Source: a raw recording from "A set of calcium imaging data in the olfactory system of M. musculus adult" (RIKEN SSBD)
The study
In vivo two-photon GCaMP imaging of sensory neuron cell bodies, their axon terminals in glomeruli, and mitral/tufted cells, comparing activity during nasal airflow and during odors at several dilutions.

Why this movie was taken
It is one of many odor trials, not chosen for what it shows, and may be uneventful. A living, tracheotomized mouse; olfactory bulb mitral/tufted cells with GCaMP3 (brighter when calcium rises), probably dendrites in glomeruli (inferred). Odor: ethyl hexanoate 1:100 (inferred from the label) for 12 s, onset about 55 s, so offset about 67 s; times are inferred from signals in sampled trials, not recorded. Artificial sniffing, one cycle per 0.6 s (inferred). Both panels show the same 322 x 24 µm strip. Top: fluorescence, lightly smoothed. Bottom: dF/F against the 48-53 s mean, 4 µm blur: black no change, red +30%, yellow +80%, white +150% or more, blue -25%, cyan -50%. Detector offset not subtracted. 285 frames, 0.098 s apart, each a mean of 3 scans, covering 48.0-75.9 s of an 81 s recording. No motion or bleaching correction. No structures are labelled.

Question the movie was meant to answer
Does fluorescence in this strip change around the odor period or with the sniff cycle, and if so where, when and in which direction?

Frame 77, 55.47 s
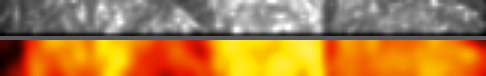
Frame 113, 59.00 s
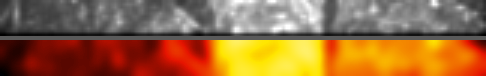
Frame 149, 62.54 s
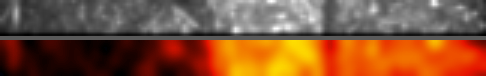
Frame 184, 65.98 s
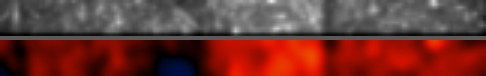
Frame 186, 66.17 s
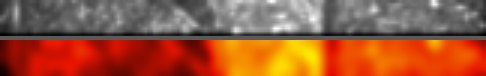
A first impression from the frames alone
The second odor sniff enlarges the response in two territories while the first loses its response, then recovers late. Seen: the first territory reaches about +70% at 55.57 s and falls smoothly to +11% by 56.35 s, with no second volley, just as the middle territory's second volley rises above its first (+115% versus +75-90%). It returns in bouts of about +28% and finally rises to +36% at 66.96 s, near the end of the odor, when neighbouring responses have declined. Inference: this could be rapid input adaptation, or lateral inhibition recruited by the neighbours that relaxes as they weaken. Lateral inhibition between glomeruli through short-axon, periglomerular and granule cells is established in general but is not shown here. The notes report that bout times differ between trials, which argues against a purely fixed sensory time course.

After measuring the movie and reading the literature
One glomerulus quits early, differently each trial
One patch of the mouse olfactory bulb answers the first odor sniff and then almost falls silent in two of four repeats of the same odor but not in the other two, while its two neighbours repeat closely, and four trials cannot tell whether those neighbours suppress it.

Causes first: no axon-terminal recording, GABA block or odor trace exists here, so mechanism is untested, and one test came out against my earlier reading.

During ethyl hexanoate three territories in this strip respond, each probably one glomerulus of mitral/tufted dendrites (inferred). The reader's description holds. In the main movie the left territory rises to +0.74 on the first odor sniff and falls monotonically to +0.12 within 0.8 s, while the middle climbs from +0.83 to +1.21. After correction for indicator decay, drive at the second sniff is about zero. Part of the neighbours' growth is indicator summation: corrected drive grows 8-26% in the middle territory in three of four trials and hardly at all in the right.

Three repeats change the meaning. The left territory's near-complete loss occurs in 2 of 4 trials, is partial in one, and in another about 65% of the drive is kept. The late recovery occurs in 1 of 4, with neighbours steady, not fading.

What is shown, for one territory in four trials, is irregular engagement. From the third sniff on it varies with absolute SD 0.136, against 0.053 and 0.080 in its neighbours (CV 0.55, 0.10, 0.17). The variation covers 20-90 µm as a unit (r 0.96-0.99). All 21 bout peaks follow a sniff peak by 0-0.2 s, so the territory stays sniff-locked but answers a different subset of sniffs each time. Averaging, blur and baseline are common to all territories and cannot make this; motion is small.

Do neighbours cause it? At sniffs 2-4 the trials with more neighbour drive have less drive here (r -0.95 and -0.97), as lateral inhibition predicts. But that is four trials and a post hoc test at its minimum p of 0.04; it vanishes when scaled to the first sniff, is weak or absent at sniffs 5-20 (-0.48, 0.03), and sniff-by-sniff residuals are weakly positive (0.31, 0.21). Early inhibition stays open (about 25%); its late release is unsupported. Fixed adaptation alone fails because trials differ. My leading inference (about 45%) is a glomerulus near threshold, in adapted input or its own circuit.

The nearest paper opened, PMC8059884, already reports adapting and facilitating glomeruli side by side, with matched glutamate and calcium, but averaged trials. PMC4585128 attributes glomerular habituation to the periphery. Left as new is the single-trial irregularity beside reproducible neighbours, not found in the passages read. The record has no paper text. Single-trial axon-terminal imaging with an odor trace, over many more repeats, would decide.

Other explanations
1. Early lateral inhibition by the neighbours (about 25%; raised after). For: across 4 trials mean deconvolved drive at sniffs 2-4 is inversely ranked, r -0.95 (middle), -0.97 (right), after a positive r at sniff 1 (0.95, 0.69); also in absolute dF (-0.94, -0.98) and for tau 0.35-0.6. Against: n = 4, the smallest attainable permutation p is 0.04, the test was post hoc, and it disappears when each trace is scaled to its sniff 1 (r 0.08, -0.14); at sniffs 5-20 r is -0.48 and 0.03; sniff-by-sniff residuals from sniff 3 are weakly positive (middle 0.31, right 0.21). Neighbours still respond strongly in T1, where the volley is kept. Release of inhibition at the late rise is not supported.
2. Fixed rapid input adaptation as the whole account (about 10%). For: cross-trial mean falls from 0.52 to about 0.2. Against: T1 keeps sniff 2 and bout times differ. Adaptation as one component is likely.
3. Odor delivery or airflow variation, amplified by a steep dose-response (about 13%). For: weak positive co-variation from sniff 3; T1 envelopes co-vary (detrended r 0.87). Against: neighbours are reproducible.
4. Motion, focus or spillover (about 3%). Against; spillover may explain 'bright'.
5. Depolarization block (about 4%): untested; calcium would be expected to stay up.

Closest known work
PMC8059884 (opened), nearest. Same: mitral/tufted glomeruli adapt or facilitate over successive inhalations of one odorant, side by side; glutamate and calcium dynamics match (index r 0.87 anesthetized); no widespread surround inhibition seen. Differs: 3-8 presentations averaged before the multi-sniff analysis. Left as new: single-trial differences in which sniffs one glomerulus answers, beside reproducible neighbours.
PMC3610170 (opened). Same: glomerular M/T calcium, habituation, trial variability. Differs: widefield; variability is in awake mice and correlated across glomeruli.
PMC4585128 (opened). Same: glomerular habituation in anesthetized mice, attributed to the periphery because nerve stimulation still worked; it cites Lecoq et al. 2009 for fast peripheral adaptation at high concentration. Differs: widefield, 30 s habituation, no sniff-by-sniff bouts.
PMC5890244 (opened). Same: one glomerulus with variable output to most ligands. Differs: single-cell recordings in awake mice; diversity is across sister cells.
PMC6175855 (opened). Same: single-glomerulus two-photon neuropil. Differs: no sniff resolution.

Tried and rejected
My first version called neighbour inhibition unsupported because sniffs 3-20 showed no negative relation; that analysis omitted sniff 2 and removed trial offsets. With them kept, residual r with the middle is -0.14 and sniffs 2-4 are inversely ranked, so I withdrew it. My claim that bouts are timed independently was also too broad: they are sniff-locked. Other adverse results: within-trial negative lags in T1 right (-0.50) and T2 bright (-0.44) that did not repeat; one T2-T4 bout time course correlated at 0.76 although the other pairs are -0.35 to 0.44; first-bright residual r 0.64; middle-right residual r only 0.18 after trial means are removed, so low correlation with the first territory is weak evidence of privacy. Late recovery as a general feature: main only. Exponential fits failed for T1 sniff 1 and some offsets and were not used. Gray-panel dF/F overstates amplitude (middle 1.64 vs 1.21). Odor-free events were picked as maxima, so their size is biased upward.
PROCESSING: the mean of 3 scans, 4 µm blur and 48-53 s baseline are the same for all territories and cannot create a trial-specific loss in one; baseline error is small (53-55 s mean within 0.03 in the first territory). The unsubtracted detector offset scales dF/F only, and the strip hides glomeruli outside 24 µm. Shared sniff peaks and GCaMP3 summation do affect the neighbours' 'enlargement'.

